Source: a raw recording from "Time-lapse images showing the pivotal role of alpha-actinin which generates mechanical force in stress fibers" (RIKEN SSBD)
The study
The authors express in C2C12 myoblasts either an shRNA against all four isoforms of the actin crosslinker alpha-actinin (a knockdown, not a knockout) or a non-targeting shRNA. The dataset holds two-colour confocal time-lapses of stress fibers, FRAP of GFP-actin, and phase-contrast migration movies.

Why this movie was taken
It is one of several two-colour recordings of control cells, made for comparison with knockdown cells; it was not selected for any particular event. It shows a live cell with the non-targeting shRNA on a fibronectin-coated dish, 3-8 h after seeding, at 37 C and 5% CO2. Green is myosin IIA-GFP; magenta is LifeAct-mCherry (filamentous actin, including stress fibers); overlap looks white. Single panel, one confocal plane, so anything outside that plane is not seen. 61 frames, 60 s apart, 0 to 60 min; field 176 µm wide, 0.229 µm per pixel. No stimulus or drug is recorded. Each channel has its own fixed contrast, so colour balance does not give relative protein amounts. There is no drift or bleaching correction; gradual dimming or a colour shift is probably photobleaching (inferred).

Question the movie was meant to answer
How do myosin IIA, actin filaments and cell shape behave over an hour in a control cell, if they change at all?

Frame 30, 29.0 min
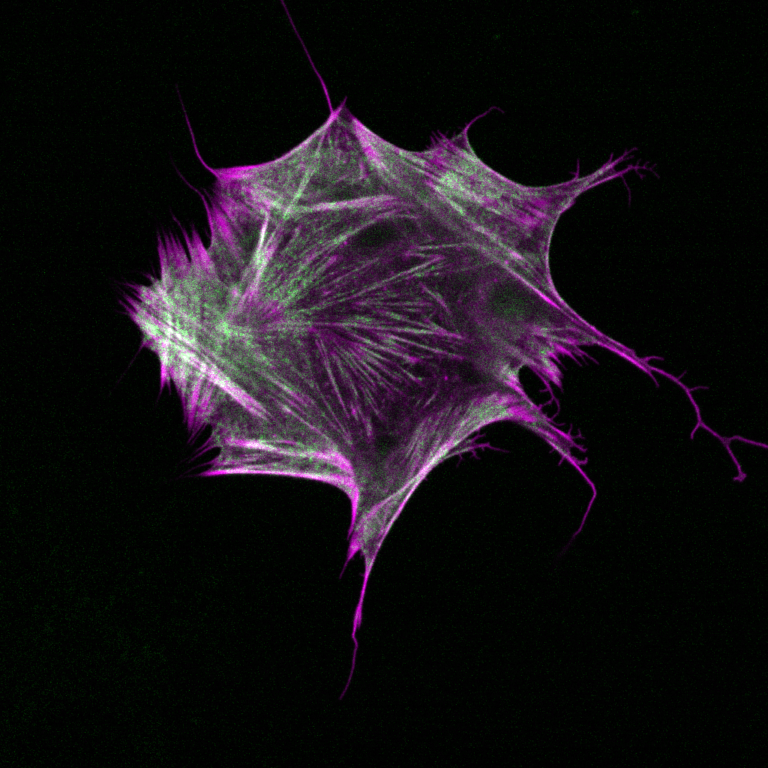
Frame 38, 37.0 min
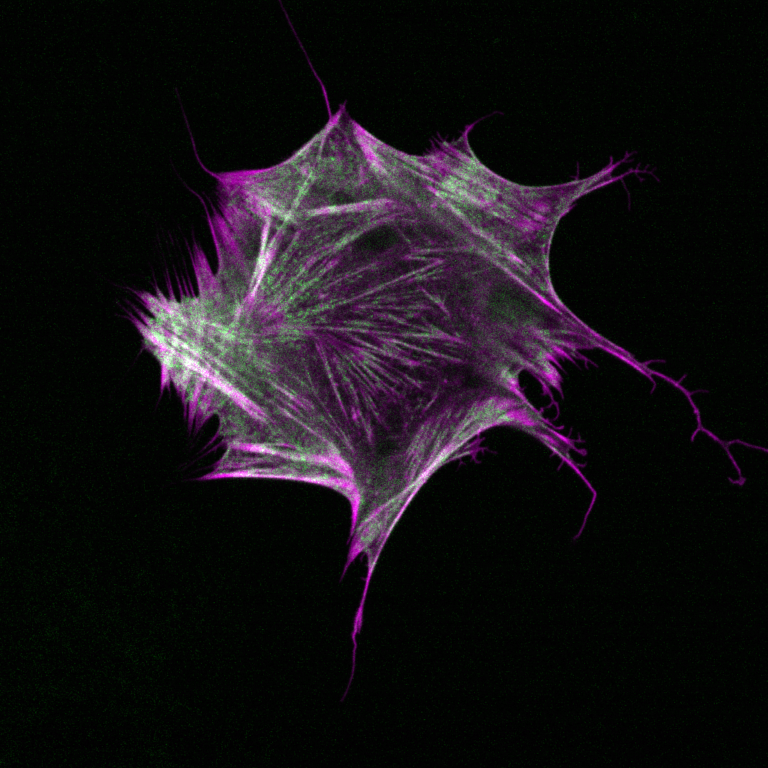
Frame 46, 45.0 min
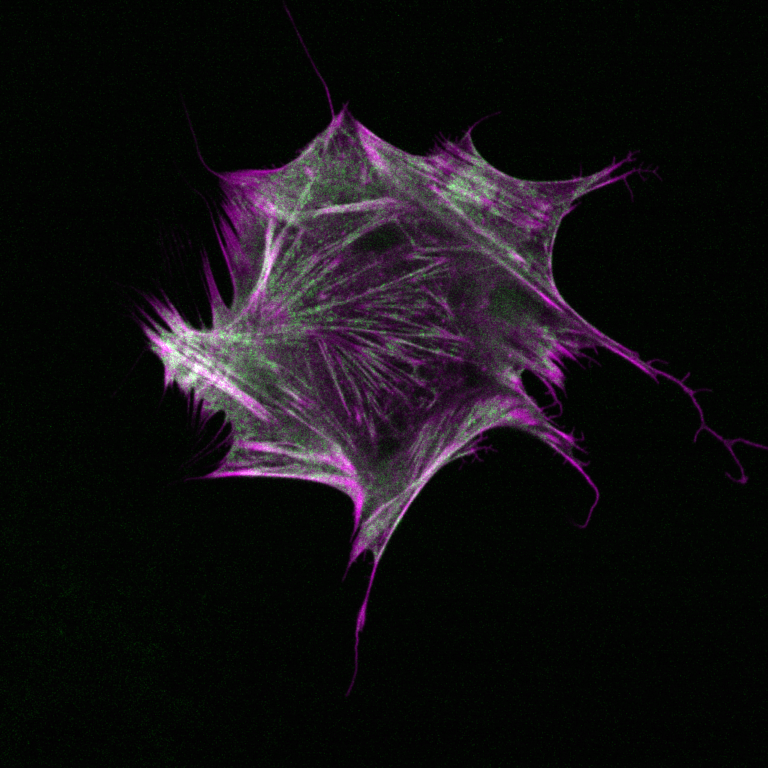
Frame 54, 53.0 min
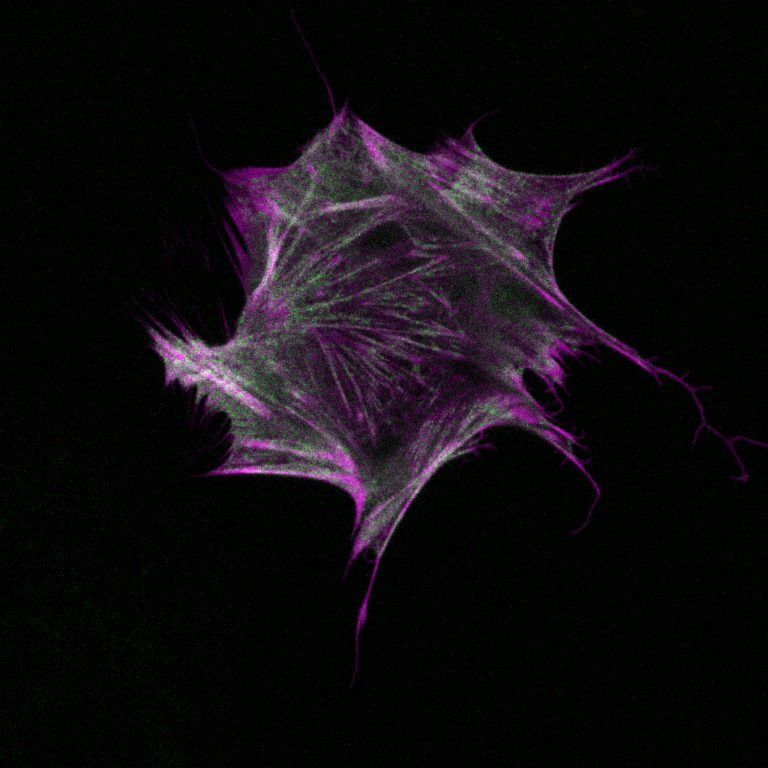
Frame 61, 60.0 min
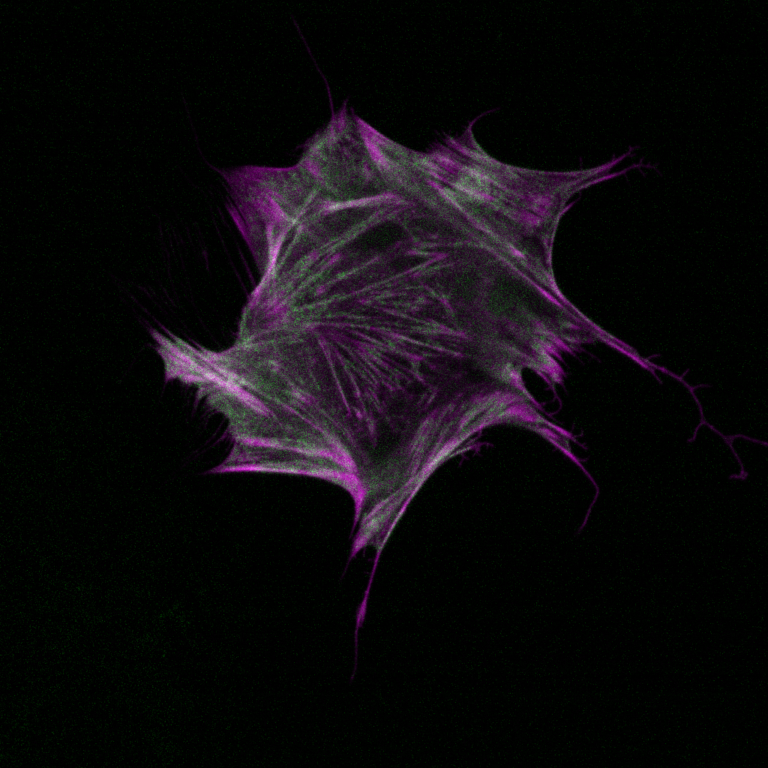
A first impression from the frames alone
An interior straight stress fiber becomes the new concave edge arc. The frames show a myosin-bearing bundle that is straight and inside the cell at 29-32 min, bowed by 44-45 min and lying along the margin by 53 min. Margin withdrawal then slows. Edge arcs are often described as forming from the margin's own actin. Here the margin appears to retreat until it meets a ready-made fiber. Inference: internal stress fibers could be reserve edge cables that decide where a retraction stops and what curvature the new edge takes.

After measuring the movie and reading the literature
Retracting edge meets tail of existing fiber
In one cell, as one side pulled back, its edge came to lie along the thin lower end of an actin-myosin cable already visible inside the cell, while the thick part of the cable stayed inside; whether the cable stopped the edge was not tested.

Untested first: whether the fiber stops the edge, and whether its material persists in the new edge. Both need a photomark or laser cut, not possible here. What follows is one bundle in one cell, 1 of 6 movies; the other five, of 10 min, offered no comparable retraction.

The upper-left side of this control myoblast withdraws and leaves retraction fibers. Inside it lies an actin-myosin bundle running toward the actin hub. Its thick part persists through 29-60 min, is nearly straight at 30 min (0.19 µm off its chord), bows to 1.98 µm at 60 min and shifts 2.9 µm inward from 15 to 60 min.

The claim that it becomes the new edge is half right. The edge ends 1.2-1.7 µm from the bundle at 5 of 5 lower positions, where the thin tail is visible inside before the edge arrives, and at 0 of 3 upper positions. At 60 min the thick part is still covered by 4-9 µm of myosin-poor lamella. The new concavity is thus a mosaic of fiber tail, hub rim and lamella edge. Tail identity before about 40 min is weak, with contrast near zero at some positions.

Evidence that the fiber limits withdrawal is mixed. The edge is slower close to the fiber at 3 of 4 comparable positions and unchanged at the fourth (0.28 vs 0.29 µm/min). Regional area loss peaks at 48-52 min, while the tail is being met, and falls only afterwards (112, 83, 43 µm2 per 4 min). The edge also stalls without contact: rows 255-275 at about 10 µm, row 225 at almost 9 µm. The bundle moves before contact, so it is not a fixed barrier. Inward pull on the region plus loss of adhesion explains the pictures as well (inference; adhesions are not imaged). Late myosin enrichment at the hub rim (1.24 to 1.54), without a LifeAct rise, leaves local assembly or compaction open.

Could processing produce it? The movie is one confocal plane, not a projection, so bundle and edge are not superposed from different stacks; but a lamella lifting out of plane could look like retraction, and a tail sinking into plane could look like brightening. Three-frame averaging in a check blurs timing by about a minute. Registration and normalisation do not create gaps of several µm. Contrast scaling and downsizing could hide a faint lamella outside the tail.

Nearest opened paper: PMC3396643, concave edge arcs moving inward to become interior fibers. Left as new: one example in the opposite order. The probable source paper could not be opened.

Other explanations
1. Reserve cable (the existing fiber bears load and stops the edge), about 15%. For: slower edge below 2.5 µm gap at 3 of 4 comparable positions; row 305 slows from 1.4 to 0.09 µm/min. Against: no slowing at (250,296), 0.28 vs 0.29 µm/min; regional area loss peaks at 48-52 min; the edge also stalls without contact, in rows 255-275 at 0.11-0.31 µm/min during 40-46 min with gaps of about 10 µm and in row 225 at 0 µm/min during 52-60 min with a gap near 8.8 µm. At (236,324) the edge arrives in one several-µm jump (48-50 min). Untested: cutting the fiber.

2. Edge cable newly assembled or compacted at the margin, about 18%. For: myosin rim-to-interior ratio along the hub segment rises from 1.24 at 50 min to 1.54 at 54 and 58 min; tail contrast is low early and rises near arrival. Against: a line is visible inside beforehand; LifeAct at the same rim does not rise (1.14, 1.11, 1.09). Untested: photomark.

3. Drift, bleaching, processing or single-plane artefact, about 2% for the edge meeting the tail; see full report.

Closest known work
Nearest opened: PMC3396643 (Shutova 2012; passages). Live cells after blebbistatin washout form arcs at concave edges that move inward and become straight stress fibers; other bundles form in the interior. Same: concave edge bundles and interior fibers exchange places. Differs: edge to interior, during recovery. What is left as new is only the opposite order in one retracting cell: an interior bundle's tail coming to lie at the edge.
Others, opened at passages: PMC4714978, arcs flow inward and fuse into ventral fibers, thinner ventral fibers often at the rear; no edge meeting a fiber in what was read. PMC8391736, invaginated edge arcs explained by tension and elasticity on patterns. PMC4812326, peripheral fibers are responsible for the geometry of non-protrusive edges. PMC6050267, rear fiber of keratocytes detaches and retracts the rear. PMC3718327, review of ventral fibers at the trailing edge. PMC4352062, tension by fiber class.
No passage read reports a retracting margin meeting an existing interior fiber. All 10 title-and-abstract searches were used; full older literature on fibroblast retraction was not reachable, so absence is weak evidence.

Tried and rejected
Rows 305-345 were first treated as bundle-free controls; closer views show the tail crossing about 300-325, so they are contact sites. Row 345 is bordered by another bright band and is not a clean control either, so no clean fiber-free control edge was found. The first ridge tracker jumped between lines at rows 270 and 300; bow was remeasured with a constrained tracker, which still jumps near mid-bundle at 15-25 min. A mask with opening lagged at spiky edges; edges were re-traced from the bundle at three thresholds, with final gaps agreeing within about 1 µm at most upper rows and up to 2.5 µm at row 300 region. In a check the search stops at -12.2 µm, so speeds above about 6 µm gap are truncated and were not used. Other movies were compared by first and last frame only.

